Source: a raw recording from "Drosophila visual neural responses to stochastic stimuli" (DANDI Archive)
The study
The authors altered ion channel expression in single cell types of the fly motion-detection circuit to ask how the timing of excitatory and inhibitory inputs relates to the speed tuning of direction-selective T4 (light edges) and T5 (dark edges) cells. T4 is excited by Mi1 and Tm3 and inhibited by Mi4 and the amacrine cell CT1.

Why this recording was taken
It is one of many in the collection, from manipulated and control flies. This living female carries RNAi against the calcium channel cacophony in CT1. T4/T5 cells express GCaMP6f (brighter when calcium rises), imaged by two-photon in the optic lobe. Left: fluorescence, fixed contrast. Right: dF/F against each pixel's 25th percentile in the clip, -100% black to +368% white, so no change is dark grey. The session included random gratings, but what was shown when is not stored. The clip covers 0 to 59.69 s, the start of a longer recording: 195 frames of 4 averaged raw frames, about 0.31 s each, assuming 13 Hz (a header says 3 Hz). Already motion-corrected; 47 raw frames were moved back, so jumps and black margins may be artefacts. Stripes or uniform flicker are probably stray stimulus light. Scale and orientation unknown.
Question for the movie: does T4/T5 fluorescence change during this minute and, if so, where, when and for how long?

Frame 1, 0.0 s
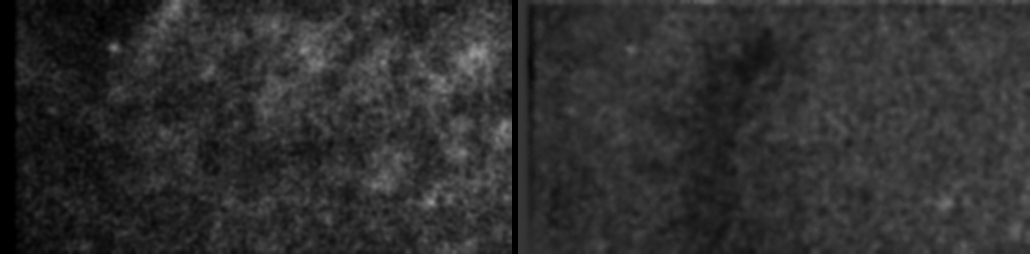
T4 and T5 neurons compute the direction of motion for the fly, T4 for light edges and T5 for dark ones. Their dendrites lie in the medulla and lobula respectively, and their axons end in the four layers of the lobula plate. Each T4 cell compares inputs from neighbouring points in the visual field: Mi1 and Tm3 excite it, while Mi4 and CT1 inhibit it from the flank, so the relative timing of these signals helps set which direction and speed it prefers. CT1 also contacts T5. Here RNAi targets the calcium channel cacophony in CT1, which probably weakens its calcium-dependent GABA release, leaving T4/T5 with altered inhibition. GCaMP6f reports the net result as calcium inside T4/T5, but this single fly cannot isolate the knockdown's effect.

At the start, T4/T5 show no clear strong response. Resting GCaMP6f marks patchy neuropil, probably clustered processes or terminals, against much dimmer tissue, and dF/F is close to baseline over most of it. A curved band through the neuropil sits some 20-40% below baseline. The resting patches on the far side of it lie in their usual places, so lower calcium in these T4/T5 processes is likelier than displaced tissue, though an effect of the recording just starting is possible. Whether a stimulus is on is unknown, and one frame cannot separate quiet cells from weak, noisy activity.

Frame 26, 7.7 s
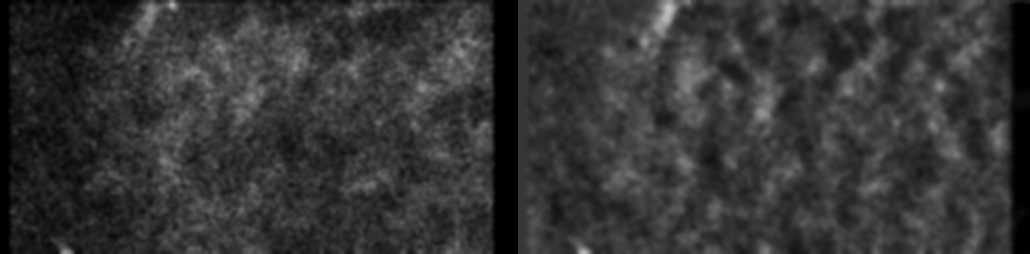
T4/T5 show no convincing calcium response in these eight seconds. The low band seen at the start recovers smoothly over about a second rather than jumping, as expected if calcium in those processes returns to rest, and until about 6 s T4/T5 then stay close to baseline almost everywhere. Quiet T4/T5 would fit a blank or weakly driving stimulus, but what the fly saw is unknown.

Between 6.2 and 6.5 s the dF/F map abruptly becomes mottled, with rises beside falls across the whole neuropil. Tissue displacement explains this better than calcium: the resting GCaMP6f patches all shift sideways together by about 4% of the field width, the empty margin switches sides at the same moment, bright structures appear at the tissue's edges, and the patches do not brighten overall. The brain probably moved, perhaps from the fly's own muscle activity, or the stored alignment slipped. Some patches also look softer by 7.7 s, so the focus may have changed slightly. The mottling persists, and a small real response could hide within it.

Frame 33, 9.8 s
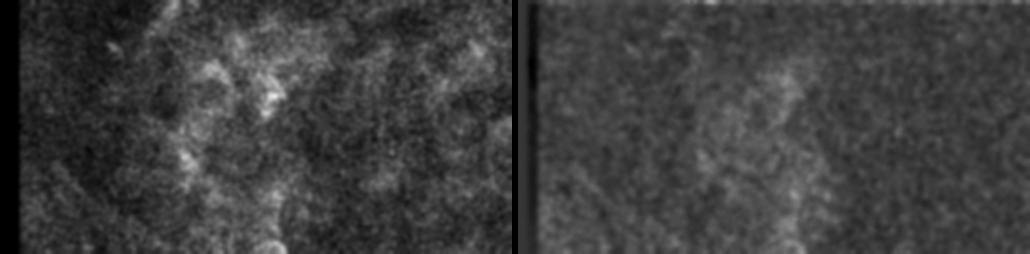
The displacement ends between 8.6 and 9.2 s: the mottling vanishes as the empty margin switches back, which supports the earlier reading that tissue shift, not calcium, produced it.

T4/T5 now show their first real calcium rise. It begins under the last of the mottling at about 8.6 s, and by 9.8 s dF/F has climbed to roughly 55-80% in one broad, curved strip of neuropil, while the neuropil beyond it stays within about 20% of baseline. Within the strip several GCaMP6f patches brighten together without the matching falls that sideways movement would leave. The resting patches on both sides are back in place to within half a percent of the field and look as they did before the displacement, so a new focal depth is unlikely to be the cause. A fainter rise also begins in dim tissue near one corner.

Neighbouring T4/T5 processes are probably receiving shared visual excitation. In four of five other flies from this collection, T4/T5 activity rises at about the same moment, which points to a common stimulus rather than to anything this fly's brain did mechanically. Which stimulus it was is not recorded.

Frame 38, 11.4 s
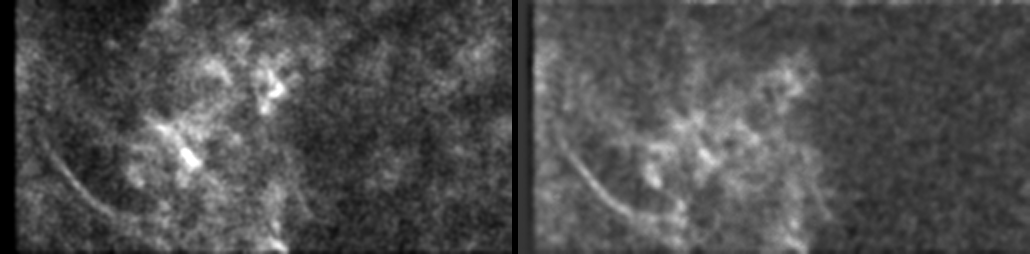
T4/T5 calcium keeps climbing, then spreads. From 9.8 to 10.8 s dF/F in the curved strip rises steadily to about 80-100%. Then, within about 0.6 s, excitation reaches neighbouring, previously dim tissue: several compact patches beside the strip and a long, thin, curved process, probably a neurite or fibre bundle, stand out by 11.1 s and are brighter at 11.4 s. The compact group rises from about 40% to 125% in that time. The neuropil on the far side of the strip stays below about 30%.

Strong excitation would produce this, as calcium channels open and GCaMP6f reveals processes too dim to see at rest. The regional limit argues against uniform stimulus light. A depth shift is unlikely, because the resting patches in the far neuropil and in the tissue above the long process keep their pattern and position throughout. A steady build-up lasting two seconds needs sustained or growing synaptic drive, since GCaMP6f itself responds faster. Adjacent groups joining in turn is what retinotopic T4/T5 processes should do when something moves through the visual field.

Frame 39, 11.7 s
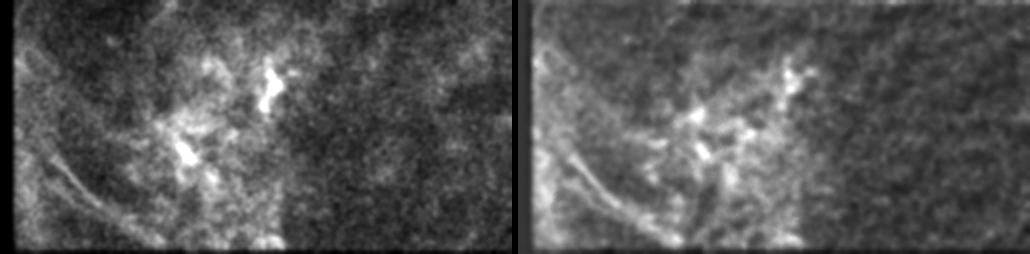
T4/T5 excitation is now strong on one side of the field: the strip's upper patch averages about 170% dF/F, its middle about 185%, and the tissue around the long process about 130%, while the neuropil beyond stays below about 35%. The long process now continues in a straight line where it curved away at 11.4 s, and a second, dimmer process appears alongside it. A neurite cannot be rerouted in 0.3 s, so these are most likely neighbouring fibres and segments lighting up one after another as calcium enters different T4/T5 cells.

The tissue as a whole also slips by about 3% of the field height in this frame. That small sideways movement can blur or offset outlines, but it cannot add brightness on one side only, and the resting patches of the far neuropil keep the same pattern after allowing for it. A slight change of focus at the long process itself is not excluded. The main change is still calcium.

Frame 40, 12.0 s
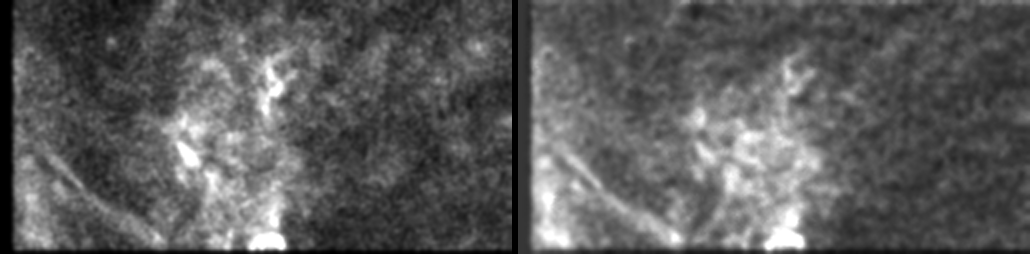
T4/T5 activity is travelling. In 0.3 s the groups that led, the compact patches beside the long process and the upper patch, begin to fall, while the lower strip jumps from about 150% to 270% dF/F and a rounded structure at the field edge grows from a small spot into the brightest object in view, above 300%. GCaMP6f rises this fast when T4/T5 are strongly driven. The long process looks broader and softer, which could be several fibres active together or a slight change of focus.

An orderly handover from one group of processes to the next is what retinotopic T4/T5 neurons should show when an edge crosses the visual field, each group firing as the edge reaches its receptive fields. In five other flies from this collection, two carrying the same RNAi and three genetic controls, activity sweeps across T4/T5 at the same time, so a shared visual stimulus is the best explanation. In a related study, T4/T5 recordings always began with light and dark edges moving in four directions (PMC13211874). Here the stimulus remains an inference.

The rounded structure could be a thick bundle of neurites, a terminal or a cell body; the field edge cuts it off, so I cannot tell. The neuropil on the far side of the strip has just started to rise.

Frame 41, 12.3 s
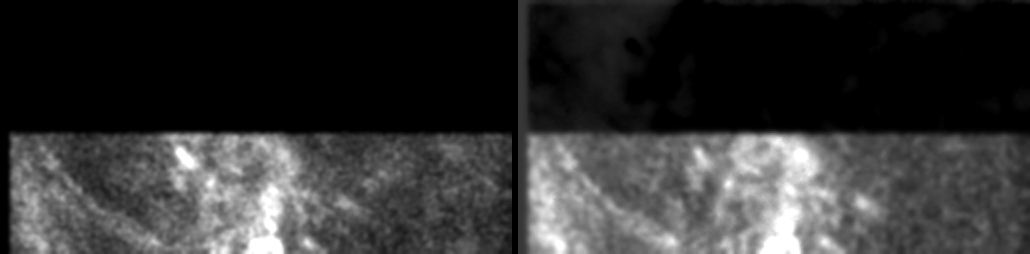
T4/T5 cells have not fallen silent: half the neuropil has simply gone unmeasured. Its signal vanishes along a straight edge within 0.3 s, to about -100% dF/F, whereas GCaMP6f in quiet cells dims gradually toward a resting glow. The surviving structures stay within about 2% of the field of where they were and look the same, so the alignment of these frames more likely slipped, perhaps misled by the bright moving activity, than the brain moved by half the field.

In the half still visible, the wave of T4/T5 excitation moves on. The lower strip and the rounded structure reach their peak, near 300% and 360%, a small spot appears beside them, and the neuropil beyond rises clearly above baseline for the first time in this episode. Behind it, the compact group beside the long process drops from about 120% to 80% and the long process begins to dim. Activity leaving one side as it enters the next is expected of neighbouring T4/T5 processes driven in turn by a moving edge.

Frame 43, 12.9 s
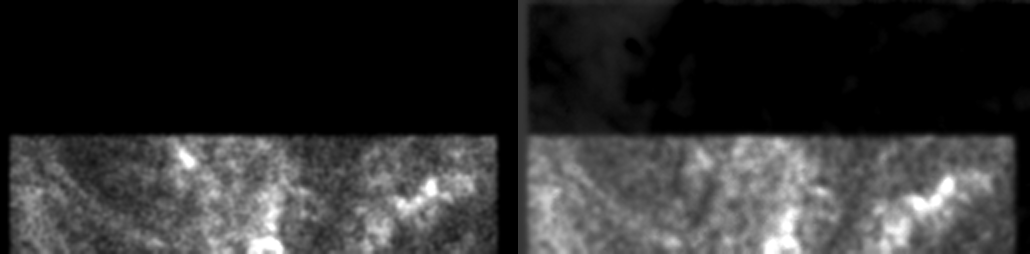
The wave of T4/T5 excitation crosses into the far neuropil, which had stayed near baseline through most of this episode. Within 0.6 s a loose patch beside the central strip gives way to a beaded band farther out, whose brightest beads reach the top of the dF/F scale by 12.9 s. The beads are probably neighbouring T4/T5 terminals or varicosities flooding with calcium as the stimulus reaches their part of the visual field.

The side that fired first dims at the same time: the lower strip is past its peak and the long process nearly fades out. A plane tilting through the tissue could give a similar handover, but the visible structures of the strip keep their shape and position to within about 2% of the field, and in other flies a beaded band of T4/T5 activity travels the same way at the same moment. Sequential excitation is therefore much the better reading. The new empty margin on the far side reflects how these frames were aligned. The rounded structure now has a darker centre, hinting at a cell body whose nucleus excludes GCaMP6f or at terminals around an unlabelled profile, although the field edge truncates it.

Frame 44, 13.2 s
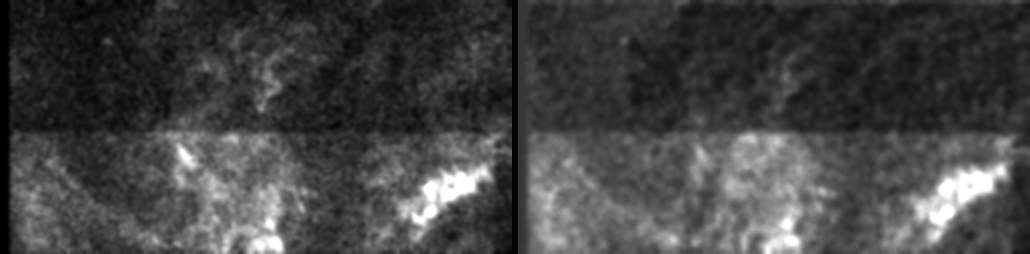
T4/T5 excitation is now concentrated in the far beaded band, which in 0.3 s fills into a thick row of rounded, closely packed structures at the top of the dF/F scale. Terminals flooded with calcium and lined up within one lobula plate layer would look like this; a row of small cell bodies is possible but would not explain why neighbours light up in sequence. The band's outer part brightens while its inner end dims, so the wave is still travelling outward along the row. The rounded structure at the field edge now resembles two adjoining bright lobes, which weakens the cell-body-with-nucleus reading.

The missing half of the neuropil returns, including a fine branched process in line with the central strip, which supports the view that its cells were unmeasured rather than silent. Its dF/F is still below baseline right up to the same straight edge, probably because this frame averages empty and filled raw frames, so this is not inhibition.

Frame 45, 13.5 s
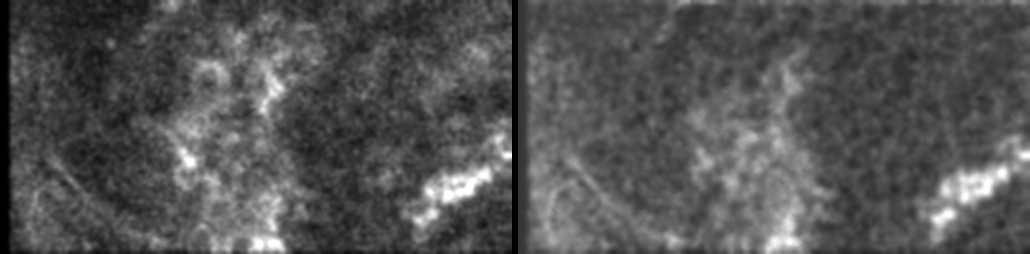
The T4/T5 neuropil is measured in full again. The straight edge is gone and the previously missing half returns to about or above baseline within 0.3 s, which supports partly empty averaging rather than inhibition. The central strip now runs unbroken across that boundary, still about 100-200% above baseline, with its branched process distinct.

In the far band, the beads dim while holding almost the same positions, and another bright spot appears farther out at the field edge, so the wave is leaving the field as the beads behind it recover. Fixed terminals dimming in place is what falling calcium should do, and GCaMP6f can decay noticeably in a few tenths of a second. The thin processes on the opposite side look sharper, but the resting patches across the field match their usual pattern, so any change of focus is small.

With less saturation, part of the band resolves into bright rims around darker centres. These could be terminals clustered around unlabelled profiles, or small cell bodies whose nuclei exclude GCaMP6f. Their turn-by-turn activation favours terminals.

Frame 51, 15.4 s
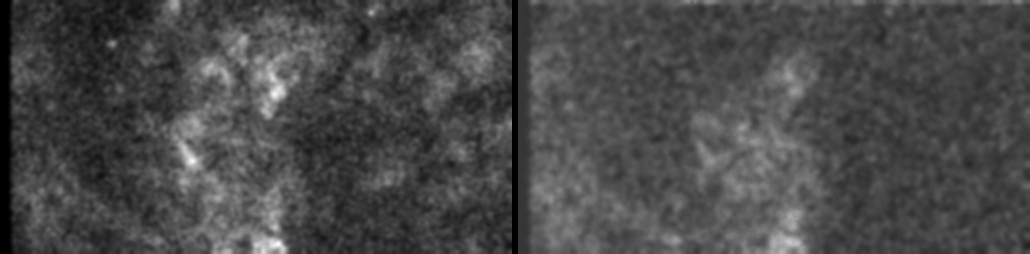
T4/T5 terminals in the far band recover quickly once the wave has passed. Their mean dF/F falls from about 100% at 13.5 s to 50% at 13.8 s and 30% at 14.2 s, dimming together in almost the same outline before the band merges into the resting neuropil. A fall of about half per frame fits calcium being cleared and GCaMP6f following it, and each bead was bright for only about 0.6 s. The resting patches around the band keep their places, so it need not have left the focal plane.

The central strip behaves differently. Its patches hold their positions and decline slowly, the lower part from about 195% to 130% and the upper patch from about 100% to 87% by 15.4 s, and the tissue around the long process falls only from about 90% to 70%. These T4/T5 processes started rising some three seconds before the far band and may receive a more sustained drive, or their calcium may be cleared more slowly. The long process itself doubles and blurs, so slight changes in focus remain possible there.

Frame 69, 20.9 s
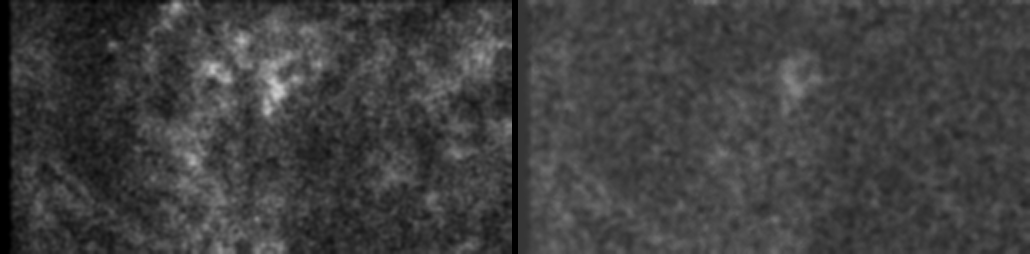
The T4/T5 neuropil settles slowly toward baseline over about five seconds, with no new response. The elevated dF/F falls step by step, from about 100% to 40% in the middle of the strip and from about 130% to 40% in its lower part, and the bright patch at its lower field edge is mostly gone by about 19 s. The tissue on the side of the long process halves, from about 70% to 35%, over the same period.

With time constants of roughly 5-9 s, this is far too slow for GCaMP6f, which usually decays within a second, so calcium itself seems to fall gradually. Synaptic drive may be waning slowly, or these heavily excited processes may clear calcium slowly. A brain relaxing back to its starting depth would also be slow, but the resting patches on both sides keep the same pattern and position throughout, so movement is the weaker explanation. Other flies in this collection lose most of their activity sooner after the same wave, including two with the same RNAi, so the long tail belongs to this fly rather than clearly to the knockdown.

One compact upper patch stays in place at about 60%, still distinct at 20.9 s, so a small group of T4/T5 processes holds raised calcium longest.

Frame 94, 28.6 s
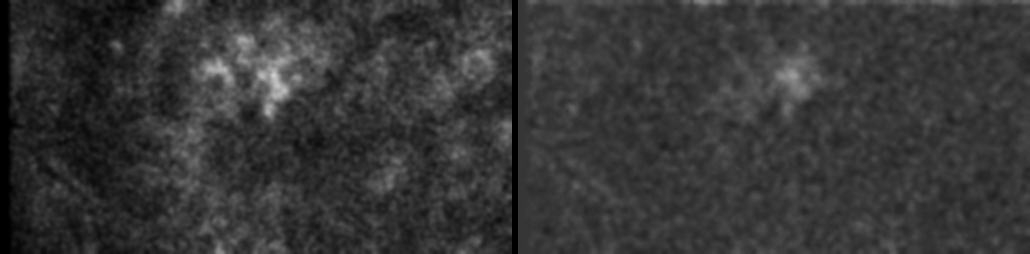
T4/T5 processes in the compact upper patch show a clear calcium response. The patch first falls to about 20-30% dF/F by 22.2-23.4 s, then brightens to about 115% between 23.4 and 24.6 s. It holds there until about 26 s and has fallen to 60% by 28.6 s. It keeps a recognisable outline in nearly the same place, while the patch beside it changes much less, and the resting patches on either side do not change, so a shift of focus is unlikely. Lasting about four seconds, it needs sustained or repeated drive, since GCaMP6f alone decays faster.

Around the onset, weaker excitation also crosses the tissue. The long process rises slightly at about 23.7 s, the lower strip reaches about 80% at 24.9 s, and a patch just beyond it brightens around 24.6-25.2 s before all three fade. This is the same order as the strong wave at 11-13.5 s. In five other flies T4/T5 activity sweeps the same way at 23.7-26 s, so a shared stimulus, probably another edge moving in the same direction, is driving them. The upper patch's longer response may reflect cells with a different preferred direction or receptive field. Nothing here can be tied to the CT1 knockdown.

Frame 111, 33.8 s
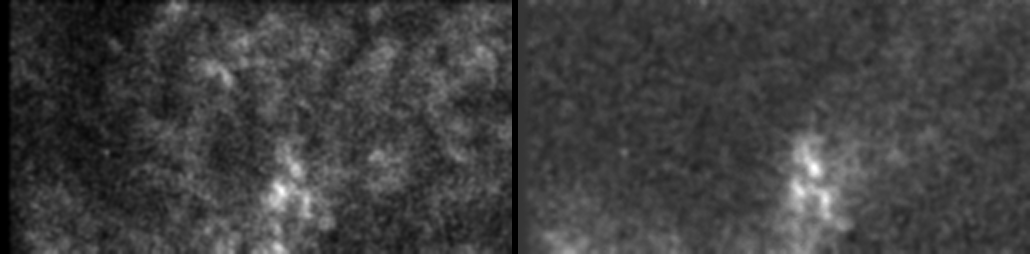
T4/T5 processes in the upper patch recover to about 20% by 32.0 s while keeping their outline, which completes a rise and fall in place and supports the calcium reading.

A new wave of excitation then sweeps T4/T5 in the opposite direction. A spot lights at the far field edge at 32.3 s, two beaded rows separated by a dark gap flare at 32.6-32.9 s, the brightest activity steps inward along the upper row at 33.2 and 33.5 s, and by 33.8 s it has reached the lower central strip while the far rows are nearly dark. Each place stays bright for only about 0.6 s, and the resting patches nearby do not move or change shape, so neighbouring T4/T5 terminals are being excited in turn. A stimulus moving the other way through the visual field would do this, and in five other flies T4/T5 activity sweeps inward at the same time.

The lower row lies where the single band ran at about 13 s, whereas the brighter upper row was not lit then. T4/T5 subtypes preferring different directions end in different lobula plate layers (PMC7069908), so the rows are probably adjacent layers with opposite preferences. In four other flies the outward and inward waves likewise light neighbouring, separate rows.

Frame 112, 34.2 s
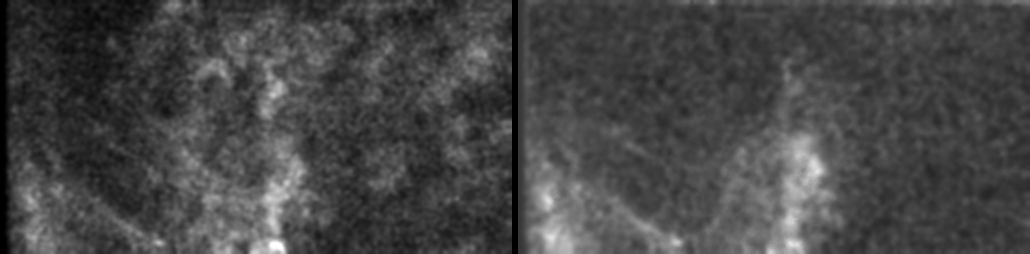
The inward wave of T4/T5 excitation enters the central strip. In 0.3 s the lower strip rises from about 105% to 165% dF/F and its separate bright spots merge into a more continuous column with a compact bright structure at the field edge. The neuropil it has just crossed falls from about 80% to 50%, and ahead of it the tissue near the lower corner rises strongly, the long process appears as a thin line with fainter strands beside it, and the upper patch starts to brighten.

These are much the same structures as in the 11-12 s episode, now recruited from the far side first. That reversed order fits T4/T5 processes with fixed places in the visual field being crossed by a stimulus moving the other way. A plane tilting back would also reverse the order, but the resting patches in the far neuropil and above the long process still match their usual pattern within half a percent of the field, so calcium is the better explanation. Dim fibres becoming visible is what GCaMP6f should do when silent cells are strongly excited. The outer part of the far neuropil is back near baseline.

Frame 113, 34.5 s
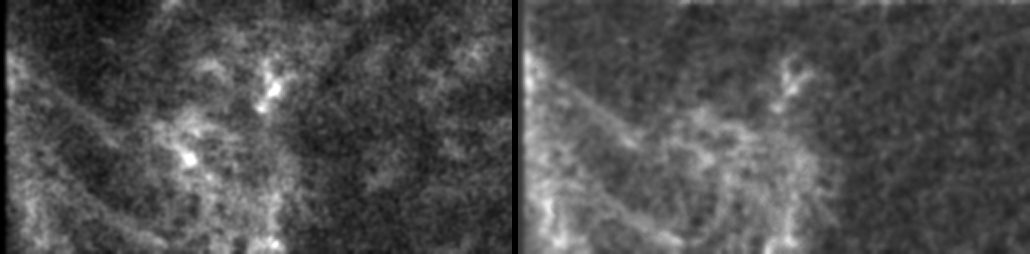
T4/T5 excitation moves on, away from the far band and toward the side of the long process. In 0.3 s the thick lower column of the central strip loses its strongest spots, while the neuropil between it and the long process rises to about 130% dF/F as a loose mesh with small dark gaps. Those gaps are probably unlabelled profiles between GCaMP6f-filled T4/T5 processes. A second long process, only a faint strand before, now runs clearly alongside the first, and tissue at that edge brightens. Neighbouring fibres appearing one after another fit different T4/T5 cells being driven in turn.

The tissue slips by about 1-2% of the field in this frame, which may soften the first process, but the resting pattern of the far neuropil is unchanged after allowing for it and stays near baseline.

The upper patch brightens again close to its old place, to about 110%, nearly its level at 25 s. Its outline looks forked, as it did at 12.0 s, so much the same group of processes is probably excited again as the wave reaches it.

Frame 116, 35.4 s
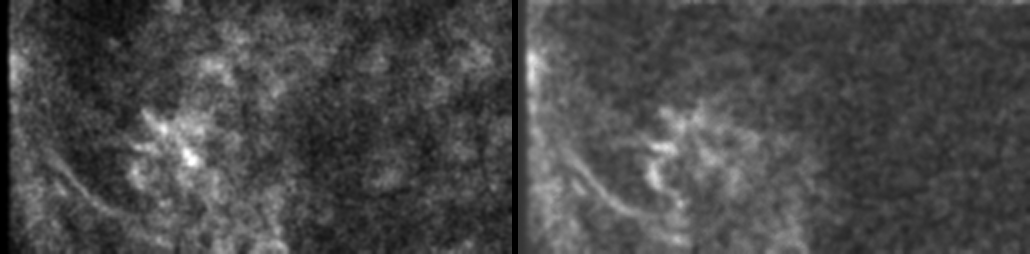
The wave of T4/T5 excitation reaches its last stations and begins to fade. By 34.8 s the loose mesh gives way to separate bright strands, and by 35.1 s the strongest are a hooked process and a short oblique one on the side nearest the long processes, where mean dF/F peaks at about 140%. Behind them the lower strip falls from about 160% to 90%, and the upper patch drops from about 110% to 30% by 35.4 s, so it was excited only while the wave passed. One long process fades while its neighbour becomes thin and sharp, probably because different fibres are active, though slight refocusing could add to it.

From 35.1 to 35.4 s the hooked and oblique processes dim almost in place, which falling calcium should produce. The far neuropil remains near baseline with its resting pattern intact. The whole passage from the far edge to the hooked process has taken about 2.5-3 s, so an edge moving at a steady speed could have driven it.

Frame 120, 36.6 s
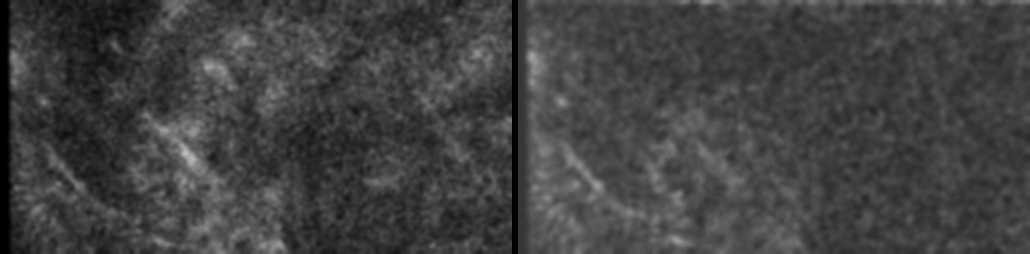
T4/T5 neuropil loses about half of its remaining signal in a second, ending the burst of bright structures that began near 32.5 s, but it does not yet reach baseline. The hooked process loses most of its signal by 35.7 s and is faint by 36.0 s. The short oblique process keeps its place and a clear GCaMP6f glow while its dF/F falls, as expected if calcium is being cleared from a process still in focus. By 36.6 s the central strip and the tissue around the long process still average about 45-60% above baseline, so calcium there falls more slowly than in the far band, as it did after the first wave.

At 36.3 s the hook's position shows a thin, incomplete ring that fades by 36.6 s, probably a labelled rim around an unlabelled profile, and the long process blurs and then sharpens again, so small changes of focus may occur locally. The upper patch is back near its old place at about baseline, and the far neuropil stays quiet throughout.

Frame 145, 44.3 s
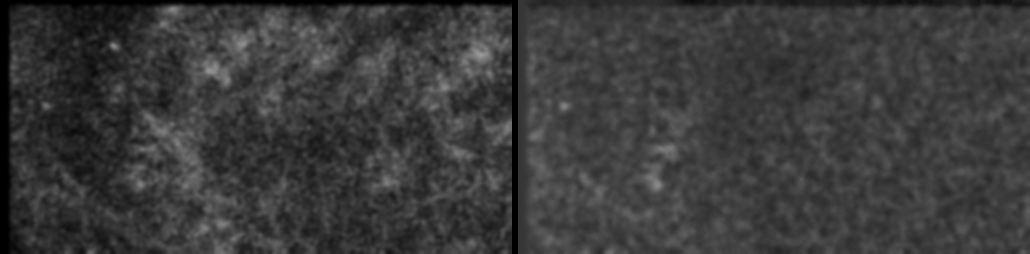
A small group of T4/T5 processes beside the central strip now brightens while most of the neuropil stays near baseline. First the remnants of the last burst fade: by 37.8 s the short oblique process has lost much of its glow, and the strip sinks to about 20-25% dF/F by 40 s. The tissue around the long process holds a plateau near 40% until about 43 s, so calcium there has not returned to rest. Then, where the hooked process lay, a faint curl strengthens from about 40.6 s, becomes compact spots by 41.8 s, is strongest at about 42.8-43.1 s, with its brightest parts near 150-190%, and has partly declined by 44.3 s.

A rise over a few seconds is slow for one brief GCaMP6f transient, so calcium would need sustained or repeated drive to these neighbouring processes. The upper patch and the resting patches on both sides hold steady throughout, which makes this a good calcium candidate, although the curl changes shape slightly as it brightens. The processes are the ones that fired last in the preceding wave, but no particular stimulus can be assigned to this slow rise.

